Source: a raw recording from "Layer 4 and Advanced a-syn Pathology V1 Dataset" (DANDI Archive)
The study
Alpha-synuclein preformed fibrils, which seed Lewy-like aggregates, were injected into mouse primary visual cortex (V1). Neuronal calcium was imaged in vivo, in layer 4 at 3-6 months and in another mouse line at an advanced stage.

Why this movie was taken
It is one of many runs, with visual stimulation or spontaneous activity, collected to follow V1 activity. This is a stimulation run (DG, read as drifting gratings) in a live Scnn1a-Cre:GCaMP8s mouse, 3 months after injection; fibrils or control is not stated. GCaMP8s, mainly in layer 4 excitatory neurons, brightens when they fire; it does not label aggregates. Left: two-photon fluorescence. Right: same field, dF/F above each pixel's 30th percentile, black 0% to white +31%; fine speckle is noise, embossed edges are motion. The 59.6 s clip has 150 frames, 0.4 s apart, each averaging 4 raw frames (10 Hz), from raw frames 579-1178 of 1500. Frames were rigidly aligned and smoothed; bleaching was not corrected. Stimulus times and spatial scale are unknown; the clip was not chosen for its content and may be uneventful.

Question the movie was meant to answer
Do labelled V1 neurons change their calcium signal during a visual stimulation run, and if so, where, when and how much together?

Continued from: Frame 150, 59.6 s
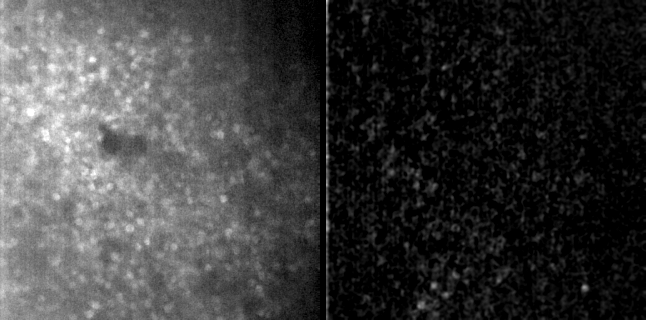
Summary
Layer 4 excitatory neurons receive visual thalamic input and excite one another and layer 2/3. Their spikes admit calcium that GCaMP8s reports, and the signal fades as calcium is cleared. The population starts near baseline (0.0 s), then small, changing sets of cells fire: single bursts from 1.6 s, a scattered group at 4.0-5.2 s, and local or scattered sets at 21.2, 33.6 and 50.4-50.8 s. Between these come lulls (16.8, 30.8 s). Members usually stop at different times. Some sets return: two somata beyond the unlabelled gap burst together at 40.8 and again at 46.0 s, and much of the 4.8 s group fires again at 52.0-53.2 s. A few cells stay raised far longer, notably one edge soma from about 4 to 16 s and from 36 to 54 s, with dips, and one beyond the gap at about 46-50 s. Activity is near baseline by 59.6 s. About half of the larger broad lifts accompany an alignment shift, including the strongest (22.0, 50.0-50.8 s); others do not (17.6, 33.6, 40.8, 52.0 s).

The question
The movie answers it partly. Labelled neurons clearly change their calcium: compact somata brighten and fade, for example at 4.8, 33.6, 40.8 and 46.0 s, against near-baseline fields at 0.0 and 59.6 s, and the strongest is obvious in raw fluorescence too. Active cells are scattered across the field; at 33.6 s they lay about 15% closer together than random draws of candidate cells, a weak excess, and at 21.2, 40.8, 46.0 and 52.4 s no closer. Coordination is brief and partial, and no convincing synchronous firing of the whole population appears. The return of the 4.8 s set at 52.4 s is the best match between any two moments more than 10 s apart (map correlation 0.41). That is what a repeated grating would do, but patterns return about as closely (0.40) in a spontaneous run of the same mouse, so it does not show visual drive. Without stimulus times, grating-driven and spontaneous activity cannot be separated. Movement limits the diffuse signals (22.0, 42.4, 50.0 s), and treatment effects cannot be assessed.

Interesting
1. The edge soma has two episodes of raised calcium lasting about 12 and 18 s, and one soma beyond the gap stays raised for about 4 s, while neighbours turn over. The half-decay of jGCaMP8s in V1 is usually well below a second (PMC10060165), so this needs repeated spiking, from sustained tuned drive or altered excitability. The persistence is fairly certain, its cause is not. Faster imaging with spike inference, stimulus times and repeated trials would help; targeted recording could test excitability.

2. Sets of cells recur: a pair at 40.8 and 46.0 s, and a scattered group at 4.8 and 52.4 s. Shared tuning, retinotopic input or recurrent ensembles could explain this; orientation preference in mouse V1 is only weakly clustered in space (PMC4974656), so scattered members would be expected. I am fairly sure that the same cells return, unsure why. Aligning the returns to stimulus direction over many trials, and comparing them with spontaneous runs, would test it.

3. Diffuse signal rises at 17.6, 33.6, 40.8 and 52.0 s without an alignment shift or softened somata. The gap rises less than equally dim tissue, so uniform laser flicker is unlikely. In layer 2/3 of mouse V1, neuropil responds reliably to gratings and is coherent over at least 200 micrometres (PMC5519560), so shared neuropil calcium is plausible, but depth change could mimic it. My confidence is moderate to low. A calcium-insensitive reference fluorophore, with running and pupil tracking, could separate these.

